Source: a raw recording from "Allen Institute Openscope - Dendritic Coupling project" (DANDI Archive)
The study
The project images apical dendrites and cell bodies of cortical pyramidal neurons together in awake mice, to ask whether their coupling depends on how well visual input matches predictions. Mice were habituated to Gabor-patch sequences and natural movies, whose patterns were violated in later sessions.

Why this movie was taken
It is one of many recordings, not chosen for its content, from a session without violations. Head-fixed male mouse 690226 (Cux2-CreERT2;Camk2a-tTA;Ai93, 125 days), anteromedial visual area; layer 2/3 pyramidal neurons express GCaMP6f (brighter when calcium rises). Two planes were recorded simultaneously: left, nominal 50 µm, aimed at apical dendrites (may include upper somata); right, nominal 171 µm, aimed at cell bodies. Bright cells can ghost at the same spot in the other panel. Blank screen 0-9.8 s; then Gabor sequences to 50.1 s (four 0.3 s images, 0.3 s blank, every 1.5 s). The mouse runs for much of the clip, with speed near zero at about 17.5-20 s and 32.5-40 s. Each frame averages three raw frames (about 0.3 s), so single images are barely resolved. Motion-corrected and denoised; contrast fixed separately per panel. Scale not recorded.

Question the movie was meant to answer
Which structures at each depth change brightness, when, and does this relate to the other plane, the stimulus or running?

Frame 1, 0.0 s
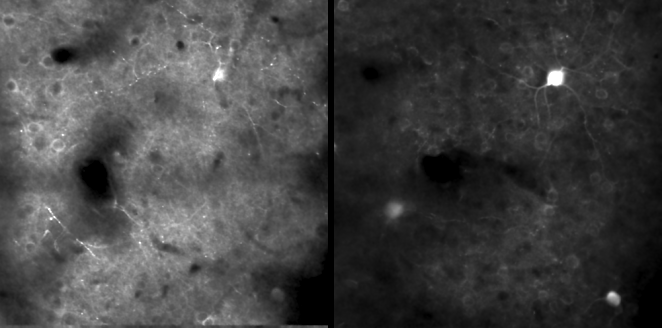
These are layer 2/3 pyramidal neurons in the anteromedial visual area of an awake mouse. Each cell normally gathers local and feedforward input on its basal dendrites, while its apical tuft in layer 1 receives much of the long-range feedback. Spikes at the soma, back-propagating spikes and local dendritic events all let calcium in, and GCaMP6f reports this as brightening. Filming both depths tests whether tuft and soma signal together, and whether Gabor sequences or running drive them.

The screen is blank, so this is a baseline without patterned stimulation. In the upper plane, thin beaded processes stand out from dense neuropil, and a few ring-like somata confirm that it is not purely dendritic. In the deeper plane most somata are dim rings, because the indicator is kept out of the nucleus, which suggests healthy cells at low calcium. One soma is intensely bright, with basal dendrites radiating from it, and two others are moderately bright. One frame cannot separate activity from high indicator expression or a filled nucleus. The bright spot at the matching place in the upper plane could be that cell's apical trunk or its ghost. Blood vessels, which lack indicator, appear as dark gaps.

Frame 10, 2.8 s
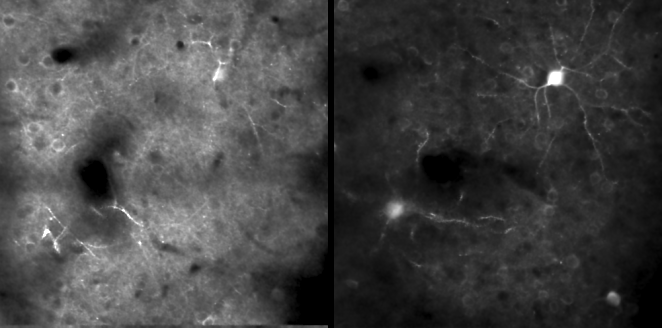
Two of the bright layer 2/3 neurons have just had a large calcium rise through their dendrites, probably from a burst of spikes propagating back into the arbors. Over the first 2.5 s the brightest cell was clearing calcium. The cell beside the large vessel meanwhile had a small event at about 1.3 s, shared by its soma and a thick fork near its upper-plane position. One dim deeper soma flared at 0.6 s and faded. By 2.5 s the vessel cell's dendrites were faintly brighter, and by 2.8 s many branches of both cells lit up within one frame, too fast to show where the signal began.

Branches near both cells' positions brighten in the upper plane too. Those above the brightest cell have a different shape from its basal dendrites, so they are probably its apical branches, although a ghost may still add to the spot. Its soma is mostly saturated, but the saturated core shrinks until 2.5 s and spreads again with the dendrites, so the soma probably shares the event. The third bright soma only dims. The screen is blank, so no Gabor triggered this, and whether running contributed cannot be judged.

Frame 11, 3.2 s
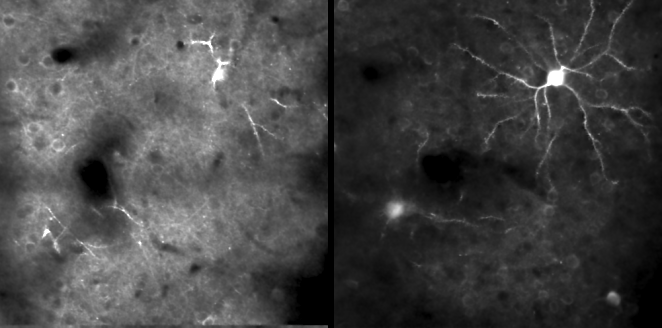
The brightest layer 2/3 neuron keeps loading calcium while the dendrites of its neighbour beside the large vessel are already clearing it, so the two cells' events overlapped but were not locked together. In the brightest cell, all the basal branches in the plane brighten together out to their far ends, and faint side branches and small spine-like bumps become visible. Such a whole-arbor rise fits a burst of spikes propagating back into the dendrites better than input confined to one branch. Continued firing probably explains the further rise, although a burst starting late in the previous frame's average could look similar.

Forked branches near this cell's position in the upper plane rise with it, including segments not matched by its basal dendrites. That supports apical-somatic coupling over a ghost alone. The soma's saturated area also spreads to cover its whole core, so its calcium is still rising, though by an unknown amount. The neighbour's dendrites dim at both depths while its soma still gains slightly, as expected of a slower, larger compartment. Most other somata stay dim and the screen is still blank, so this looks cell-specific and not driven by a Gabor.

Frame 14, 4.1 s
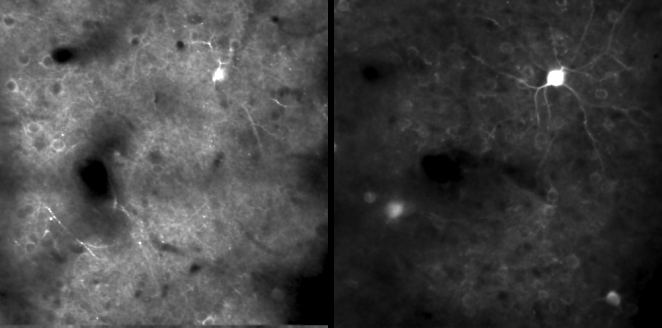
The brightest layer 2/3 neuron has probably stopped its burst and is clearing calcium, through pumps, exchangers and uptake into stores. Its dendrites dim only slightly by 3.5 s, drop steeply by 3.8 s and then fade more slowly, a course that fits GCaMP6f decay once spiking ends. Fine distal branches and spine-like bumps nearly vanish while thick proximal dendrites stay visible. Thin branches extrude calcium faster for their volume, but they also hold less indicator, so this does not prove faster clearance. Its presumed apical branches fade in parallel, again supporting coupling, while the soma remains saturated.

The neighbour's dendrites return to near baseline. Beside it, a previously dim soma appears faintly at 3.8 s and brightens by 4.1 s, as a beaded process near the matching upper position also brightens. The process is too elongated to be that soma's ghost and may be its apical dendrite, though continuity is unseen. The screen is still blank, so these events probably reflect internally generated or running-related activity.

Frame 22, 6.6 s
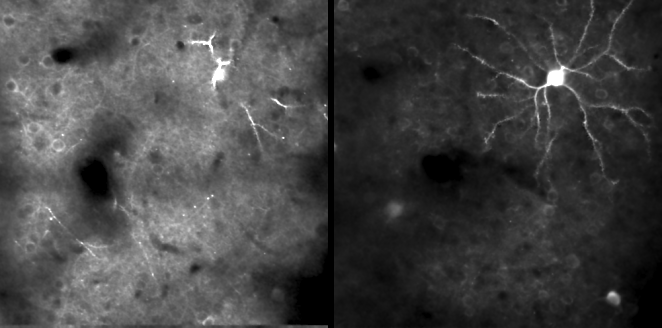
The brightest layer 2/3 neuron finishes clearing its first calcium load and then fires again, probably in a second burst. Its basal dendrites fade until about 6.0 s, are clearly rising by 6.3 s and are brighter still at 6.6 s, when every visible branch glows to its tip and spine-like bumps reappear. Thin distal branches stand out early, as expected where a large membrane area feeds a small volume, so this need not mean the event began there.

The forked branches near its upper-plane position, and two or three more distant segments, rise in the same frames. This repeat strengthens the case that they belong to its apical arbor, without showing which compartment leads. A row of puncta farther away also brightens, possibly axonal boutons.

The third bright deeper soma, near the lower edge, has an event of its own: it roughly doubles between 4.7 and 5.4 s and then declines. Its brightness is therefore partly calcium, not only high expression or a filled nucleus.

The neighbour by the large vessel keeps dimming, and the small soma beside it fades, so the cells are not locked together. The screen remains blank, so no Gabor drove this burst.

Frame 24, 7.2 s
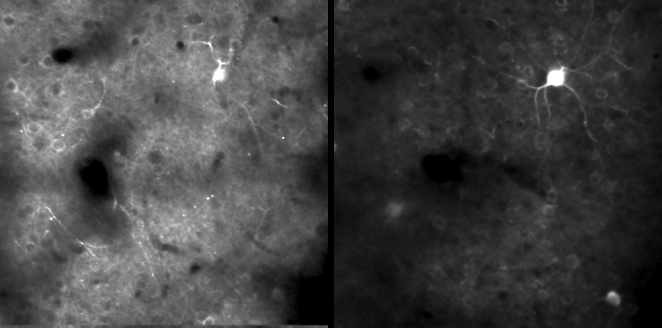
The brightest layer 2/3 neuron has ended its second burst and is clearing calcium again. Its basal dendrites dim modestly by 6.9 s and steeply by 7.2 s, when distal branches and spine-like bumps nearly vanish while thick proximal trunks remain visible. This repeats the slow-then-steep fall of the first event; a few last spikes early on, or indicator near saturation, could explain the slow start. The forked branches in the upper plane and the more distant segments fade in step, so both the rise and the decay are shared across depths, as expected if one cell's spikes load its whole arbor. The soma stays saturated.

The row of distant puncta does not fade with this cell, so it probably belongs to another neuron's axon or dendrite. Meanwhile a small upper soma at the edge of the large vessel brightens at 7.2 s together with the curved process that leaves it. The two look joined, so this is probably a superficial neuron firing into its own dendrite, and no deeper partner is needed. The screen is still blank.

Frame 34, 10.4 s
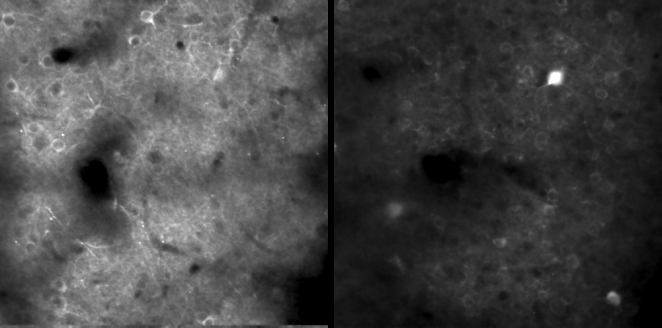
The neuron beside the large vessel fires again, probably a brief burst, while the brightest neuron is still clearing its second calcium load. By 7.9 s the neighbour's thin basal dendrites light up well away from its soma, and a thick, forked process near its matching upper position brightens too. Both dim by 8.2 s and are nearly gone by 8.8 s. Their shapes differ, so this is probably apical-somatic coupling in a second cell, not a ghost, though which compartment led is unresolved. The bright soma near the lower edge has a second large event of its own, peaking at 8.2 s.

The brightest neuron's basal dendrites reach their dimmest by about 10 s. Its upper-plane spot fades with them while the saturated part of the soma shrinks, so part of that spot may be a ghost.

Gabor sequences began at 9.8 s. By 10.1-10.4 s the neuropil brightens across most of the upper plane and less in the deeper one, and an upper ring-like soma with attached processes, a process above the large vessel and a small deeper soma flare. Neuropil pools many axons and dendrites, so this looks like a population response to stimulus onset, although spontaneous events also occurred during the blank.

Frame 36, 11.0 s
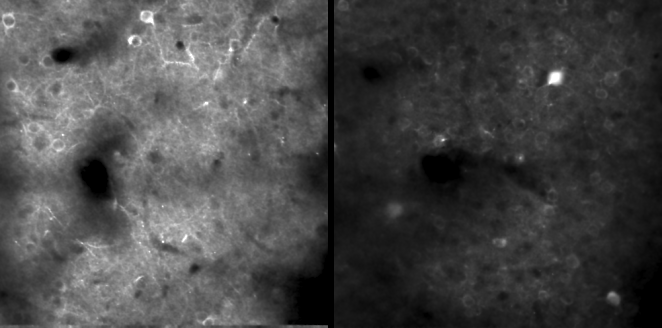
The tissue responds broadly to the first Gabor sequence: neuropil in both planes rises until 11.0 s, beyond anything in the upper plane during the blank, probably because many axons and dendrites are active at once. Several layer 2/3 neurons load calcium on top of it. In the upper plane, two neighbouring ring-like somata are bright at 10.7 and 11.0 s with their nuclei still dark, and a third, farther away, follows more weakly. A bumpy, probably spiny dendrite beside a small vessel lights up by 10.7 s and peaks at 11.0 s, when a fainter stretch running toward one of these somata is visible. That soma peaks one frame earlier, so it may drive the dendrite, but continuity is not certain.

The brightest neuron's basal dendrites stay dim, so its spikes probably do not explain this dendrite's rise. Two upper puncta and a beaded process farther off rise with the dendrite, so they could be other pieces of one arbor crossing the plane. In the deeper plane, small spots above and beside the large vessel brighten by 11.0 s without clear upper partners.

The process above the vessel has faded, so responses are staggered. Visual drive fits well, but repeats and running need checking.

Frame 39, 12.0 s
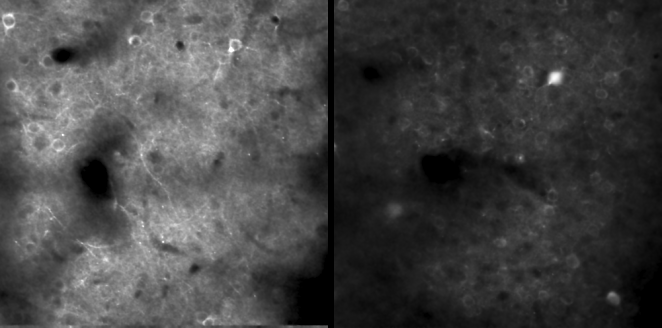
Calcium activity passes to a different set of layer 2/3 neurons as those from the first Gabor sequence clear their load. The upper soma and the bumpy dendrite that may belong to it both fall sharply by 11.3 s, and by 11.7 s about a quarter of each rise is left. This parallel decay favours one cell but does not prove it. The adjacent soma fades more slowly, and the two puncta that rose with the dendrite fall with it. The neuropil also starts to settle, but stays above its blank level.

Another upper soma rises slightly at 11.3 s and strongly by 11.7 s with its nucleus dark. An attached process brightens too, so it probably fired. A beaded process above the large vessel lights up at 11.3-11.7 s and dims by 12.0 s, when a long, thin neurite beside the vessel appears, with no clear deeper partner; it could be a dendrite or an axon.

In the deeper plane, a short process above the vessel flares at 11.3 s, then fades. The brightest neuron's soma drops wholly below saturation by 12.0 s, so much of its brightness was calcium. The second sequence began near 11.3 s but has not reached the phase when the first group peaked, so repeatability remains untested.

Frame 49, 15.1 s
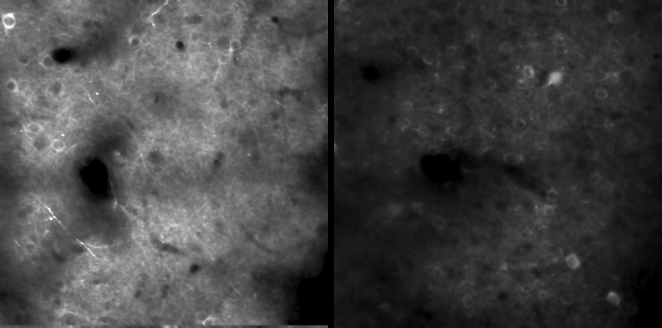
Activity keeps moving between layer 2/3 neurons rather than rising across the population as it did at Gabor onset. Two neighbouring upper somata, probably those from the first Gabor sequence, load calcium again by 12.6 s, at a similar phase of the second, but stay dim at that phase of the third (14.2 s). The bumpy dendrite beside them barely rises this time, which weakens the link to one of these somata. Any visual drive is therefore unreliable, or perhaps adapting.

Deeper somata flare in turn: one at 12.9 s, another at 13.6 s, and a third peaking near 14.5 s and still bright at 15.1 s. A small soma between the vessel neighbour and the large vessel brightens by 12.6 s, dips by 13.3 s and rises again at 14.2 s. It is a different cell from the small soma of 4.1 s, which lies on the neighbour's other side. A beaded upper neurite brightens with it but stays bright through the dip, so it is probably another cell's process or locally active. A branched upper dendrite appears at 15.1 s without a clear deeper partner.

The brightest neuron's soma keeps dimming slowly, through slow clearance or dwindling spikes.

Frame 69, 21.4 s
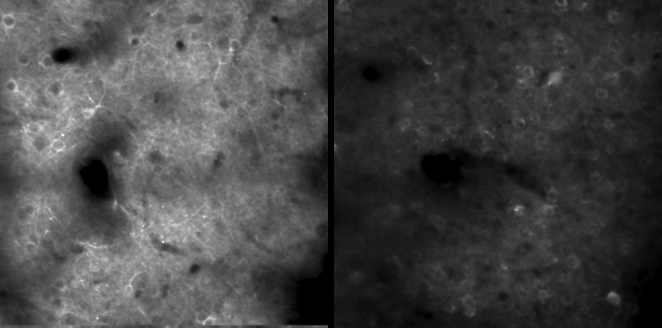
Upper-plane neurons keep firing in turn, and several reveal their dendrites. A soma near the lower edge flares with an attached dendrite at 15.4-15.8 s. Another, with faint dendrites at 16.1 s, carries a very large calcium load by 17.0 s, probably from a burst, and its radiating dendrites brighten too. It has mostly cleared by 18.3 s. In the deeper plane only a faint spot follows it, at about a tenth of the size, as expected of leak between planes, so this is a superficial neuron. One of the upper somata from the first Gabor sequence is bright at 16.4-17.0 s while the bumpy dendrite stays nearly quiet.

By 20.5 s the soma at the edge of the large vessel lights up with its curved, forked dendrite, repeating its event of 7.2 s, and both have largely faded by 21.4 s. Two other upper somata brighten with it.

In the deeper plane, one soma flares at 17.0 s, another climbs through the pause in running to peak at 20.2 s, and a third is bright at 21.4 s, while the brightest neuron keeps dimming.

Few large events begin at 18.3-19.2 s, when the mouse is nearly still, and activity returns after running resumes. Running may help, but one pause cannot show it, and Gabors continued throughout.

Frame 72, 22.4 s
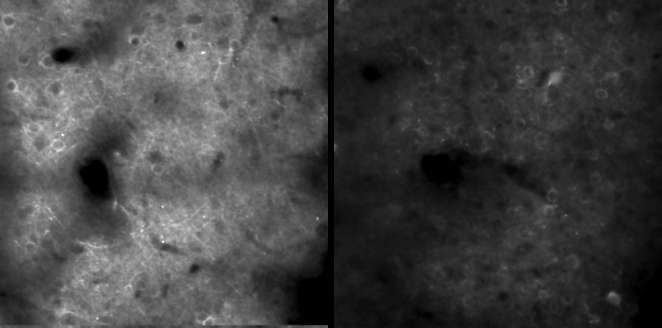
A branched dendrite in the upper plane takes up a brief calcium load and clears it within about a second. Already faint at 21.4 s, it lights up along its whole visible fork at 21.7 s together with a nearby straight segment. Both drop sharply by 22.1 s and are nearly at baseline by 22.4 s, so they probably belong to one arbor. No deeper soma shows a matching rise. The deeper soma that was bright at 21.4 s has faded by 21.7 s and lies elsewhere, so the parent cell may be outside both planes. A back-propagated burst or a dendritic event could each produce this.

An upper ring-like soma brightens on one side at 21.7 s and then fades, while a punctum to one side of it persists through 22.4 s, perhaps a bouton or a process crossing the plane. The neuron above the large vessel finishes clearing its load. The branched dendrite peaks around the blank between Gabor sequences, but one event cannot establish stimulus timing.

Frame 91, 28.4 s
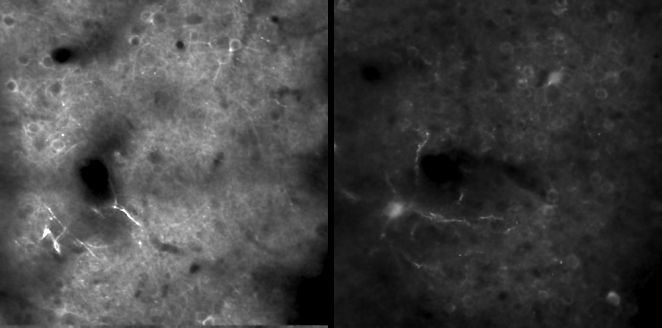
The deeper neuron beside the large vessel, probably the vessel neighbour of earlier notes, fires twice in about a second, and the second event loads its whole arbor. Its soma, basal dendrites and thick upper fork rise together to a first, smaller peak at 27.4 s, the dendrites fall back at 27.7 s, and all then jump by 28.4 s. The large event rises as abruptly as the one at 2.8 s, so this is two bursts, not one slow build. The dendrite at the vessel's lower edge follows both, which again suggests apical-somatic coupling. In the first event the upper fork reaches more than half of its later peak but the soma only about a quarter, so apical and somatic amplitudes do not scale simply; indicator near its ceiling could contribute.

A beaded upper neurite nearby brightens by 25.2-25.5 s, before the soma is obvious, but is already fading as the deeper cell climbs, favouring a separate source.

Elsewhere, an upper soma with attached processes brightens from 24.3 s and peaks near 25.8 s, and another near the lower edge flares with its dendrite around 27.4-27.7 s. The two bursts fall in consecutive Gabor sequences but at different phases, so no single image explains them.

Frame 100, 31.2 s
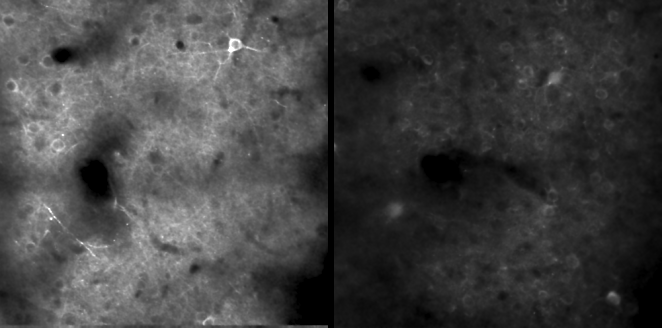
The neuron beside the large vessel has probably stopped firing and is clearing calcium. Its basal dendrites dim steeply by 29.0 s and have nearly vanished by 29.6 s, while its soma fades gradually through 31.2 s, as expected for a compartment with less membrane per volume. The thick forked process at its matching upper position and the dendrite at the vessel's lower edge fall over the same period, so decay is shared across depths, as in its earlier event. A long, straight, beaded neurite beside that fork instead brightens at 29.0-29.6 s and stays bright, so it probably belongs to another cell or is locally active, and nearness alone does not establish coupling.

The dendritic pieces that answered the first Gabor sequence flare together weakly at 28.7-29.0 s, after the ring-like soma near them has already peaked and dipped at 28.1-28.4 s, so that soma need not own them. Meanwhile, an upper soma with radiating dendrites, modestly active at 29.3 s, loads calcium abruptly between 30.9 and 31.2 s, probably in a burst. Its nucleus stays dark and no deeper soma matches it. Three deeper somata flare briefly around 29.0-29.3 s. These staggered events fit sparse firing better than a common response to Gabors or running.

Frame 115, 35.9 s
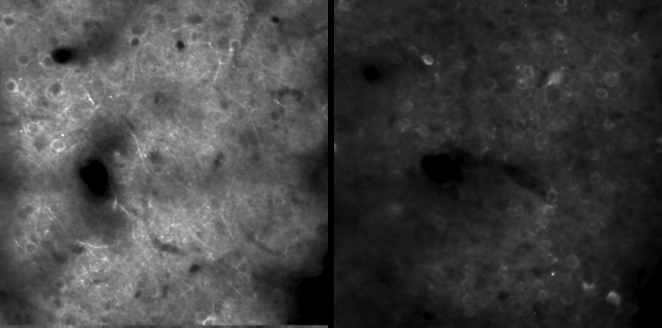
Layer 2/3 neurons keep firing in turn after the mouse nearly stops at about 32.5 s, so running is not required for these large events. This weakens my earlier suggestion that running helps, although lower overall activity at rest is not excluded.

The upper neuron with radiating dendrites stays heavily loaded through 32.8 s, probably by continued spiking, then clears steeply by 33.4 s. Its soma is a faint ring by 35.9 s, while a descending branch fades less, perhaps through slower clearance, local input or overlap with another process.

In the deeper plane, two somata brighten around 32.8 s, then a third rises by 33.4 s, stays strong through 35.3 s and falls by 35.9 s. A round upper spot exactly above this third soma follows it at about 8% of the size, without processes, so it is probably a ghost. Another deeper soma, beside the bright one near the lower edge, starts rising from about 35.0 s. The small upper neuron at the large vessel's edge lights up with its curved process at 34.0-34.4 s and is dim by 35.3 s, unlike the third soma. A short dendrite near it and fine neurites beside the vessel light up at 35.9 s.

The long beaded neurite fades only from about 32 s, well after the vessel neighbour's dendrites, favouring a separate source.

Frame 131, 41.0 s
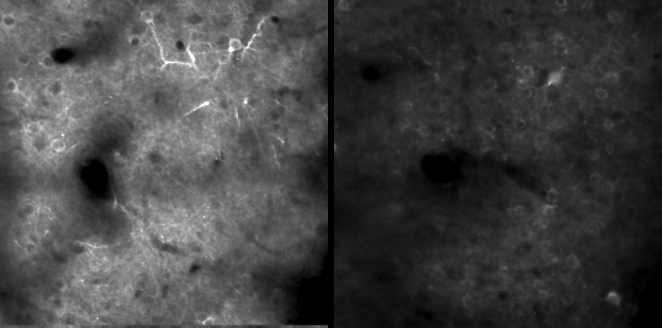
The dendritic pieces that answered the first Gabor sequence flood with calcium again, more strongly than before. All are quiet at 40.0 s, rise by 40.7 s and are intense at 41.0 s: the forked dendrite beside the small vessel, the stretch descending from a ring-like soma, a tapering segment, a bumpy process and the two puncta. Moving together a second time, they probably form one arbor, so the puncta are unlikely to be boutons. The soma beside the descending stretch has risen only partly by 41.0 s, so the arbor is ahead of it; a parent cell outside both planes is possible.

These are not the brightest deeper neuron's apical branches. The fork that rose with it at 3.2 and 6.6 s stays dim, its basal dendrites rise by only a few percent of that earlier size, and its soma has a small step at 40.3-40.7 s. Another upper ring-like soma flares at 40.3 s, before the arbor.

Earlier, with the mouse still, the deeper soma that began rising near 35 s flares strongly at 38.8 s, and an upper soma at the tissue's edge flares with it, though little else does. Running resumes around 40 s, so arousal or movement may have helped, but one coincidence cannot establish that.

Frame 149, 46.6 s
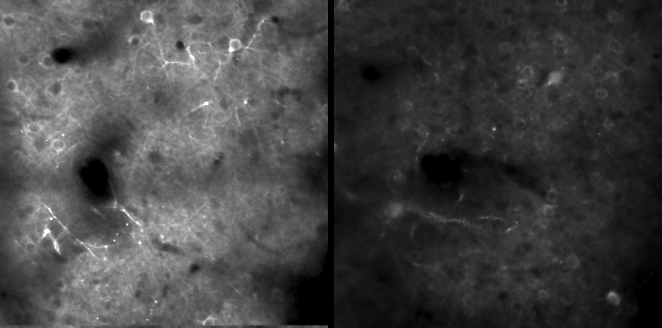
The upper arbor that flooded at 41.0 s clears and then loads again, while two ring-like somata near it follow their own courses. The arbor has largely faded by 41.9 s. The soma at the end of its descending stretch peaks about 0.6 s after it and stays bright until about 43.5 s with the arbor dim, so either it clears more slowly and fires on its own, or the arbor belongs to another cell. The second soma flares with its radiating dendrites at 41.6-41.9 s, dims, then strengthens again at 43.5 and 45.7 s while the arbor stays quiet, so it probably fires repeated bursts. By 46.6 s the fork, tapering segment and distant pieces return together, at roughly 60% of their earlier rise, with the first soma, supporting one arbor. The brightest deeper neuron takes no clear part.

At 46.6 s the vessel neighbour's soma, long basal dendrites and matching thick upper fork also light up, repeating its apical-somatic coupling. The nearby beaded neurite is already bright by 44.8 s, again favouring a separate source. A long upper dendrite flares only around 42.9 s, without a clear deeper partner. The two arbors coinciding at 46.6 s could share input, but their histories mostly differ.

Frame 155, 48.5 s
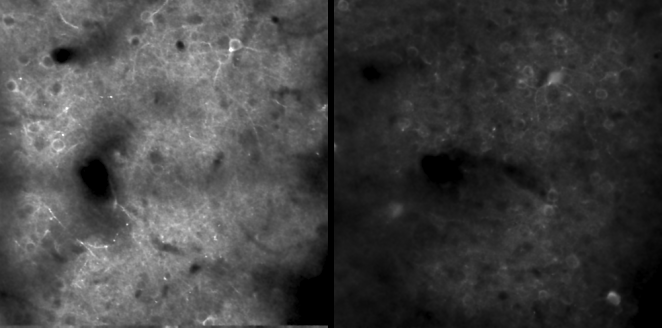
The vessel neighbour ends its burst and clears its calcium. Its soma brightens further by 47.0 s, then its basal dendrites fall steeply by 47.3 s and are almost gone by 47.6 s, while the soma fades slowly through 48.5 s. The matching thick upper fork and the dendrite at the vessel's lower edge fall alongside, repeating the shared decay. The beaded neurite again outlasts them.

The upper arbor that returned at 46.6 s also drops out by 47.3 s, together with the ring-like soma its descending stretch points to. This time soma and arbor fall in step, which favours one cell, but the earlier mismatches leave ownership open.

Two short upper dendritic pieces light up at 47.3-47.6 s, peaking with a deeper punctum that is offset sideways. The punctum was already at nearly half its peak by 46.6-47.0 s, when the upper pieces had barely risen. It could be their oblique apical trunk crossing that plane, with calcium rising there first, but continuity is unseen. A curved process beside the smaller upper vessel brightens by 48.5 s. A Gabor sequence starts near 47.3 s, yet one coincidence cannot show visual drive.

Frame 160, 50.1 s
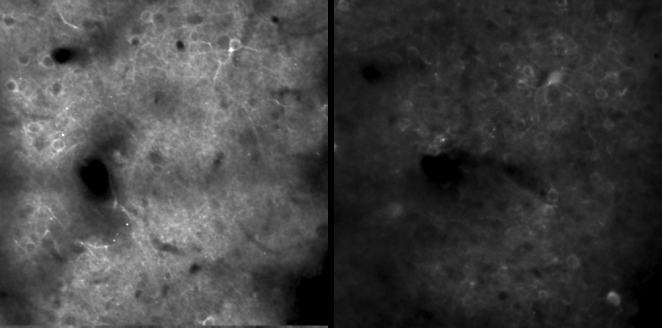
One upper layer 2/3 neuron fires a brief burst, and others follow in turn. Its ring-like soma and proximal dendrites strengthen slightly at 48.8 s, peak at 49.2 s, then fall back by 49.8 s, so the calcium load was short and probably came from few spikes. Soma and branches rise together, and no deeper soma matches. A short upper dendrite in another part of the tissue flares only at 49.2 s, and the curved process beside the smaller upper vessel peaks around 49.5 s. In the deeper plane, a small cluster at the large vessel's upper edge lights up at 49.8-50.1 s without a clear upper partner.

The vessel neighbour's soma keeps dimming, and the beaded neurite at last fades too. A Gabor sequence begins near 48.8 s, but these staggered onsets do not suggest one shared response. Across the clip, the strongest pattern is coupling within individual cells, shown best by the vessel neighbour. The start of the Gabor block coincided with a broad rise, but links to single sequences or to running remain unproven.

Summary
Layer 2/3 pyramidal neurons take up calcium when they spike or when their dendrites generate events, then pump it out; GCaMP6f reports the balance. During the blank screen, the brightest deeper neuron filled its basal and presumed apical branches at about 2.8-3.2 s and again by 6.6 s, then stayed nearly quiet; its soma fell below saturation by 12.0 s. A bright soma near the lower edge had separate events at 5.4 and 8.2 s. The neuron beside the large vessel fired at 2.8, 7.9, 27.4, 28.4 and 46.6-47.0 s, after a small event at 1.3 s; its basal dendrites and a thick fork near its upper position rose and fell together. When Gabors began at 9.8 s, neuropil brightened in both planes until 11.0 s and several somata and dendrites flared. Afterwards neurons fired in turn, including a superficial one at 17.0 s and 31.2-32.8 s. One upper arbor lit up at 11.0, weakly at 29.0, most strongly at 41.0 and again at 46.6 s. Large events continued while the mouse was nearly still. Most deeper somata remained dim rings.

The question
The movie answers it partly. Somata, dendrites and neuropil changed at the upper depth; somata, basal dendrites and neuropil at the deeper one. Coupling between planes is best supported by the vessel neighbour (basal dendrites and upper fork, r = 0.95) and, in its two bursts, by the brightest neuron. Isolated bright somata ghost into the other plane at up to about 9%, so the spot above the brightest soma may be partly ghost, but the branches are not. Which compartment leads is unresolved. Blank-screen events show that Gabors are not required. The start of the Gabor block coincided with the clip's largest neuropil rise in the upper plane, and the same mouse showed one at 10.1-10.4 s in another session while resting, so this is probably a visual onset response. Activity did not lock reliably to later sequences. New events were somewhat rarer in the two pauses than during running, but no more so than chance shifts of the running record would give. In layer 5 of primary visual cortex, vision and running raise activity without changing soma-tuft coupling (PMC6974354); this clip cannot test that here.

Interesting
1. The upper arbor of 11.0, 29.0, 41.0 and 46.6 s moves as one, yet the ring-like soma it points to is bright without it at 12.6 and 16.4-17.0 s, peaks before it at 10.7 s and after it at 41.6 s. The soma's spikes may sometimes fail to fill the arbor, or another cell may own it. I am sure of the mismatch, not of the cause. Trace the arbor in a z-stack, then image soma and branches faster with somatic electrophysiology.

2. A beaded neurite beside the vessel neighbour's upper fork repeatedly outlasted that cell's dendrites and brightened without them (12.6-17, 25.2, 29.3-32, 44.8-47 s). It may be another cell's process or a locally active dendrite. I am fairly sure of the different time course, not of the cause. Sparse labelling and tracing would decide its identity; local glutamate imaging would test for sustained input.

3. The neuropil rise at Gabor onset faded over several seconds although sequences continued. Adaptation, novelty or arousal after the blank could explain it. I am fairly confident of the rise, less so of the cause. Repeated blank-to-Gabor switches with pupil tracking, and a luminance-matched uniform screen, would separate them.

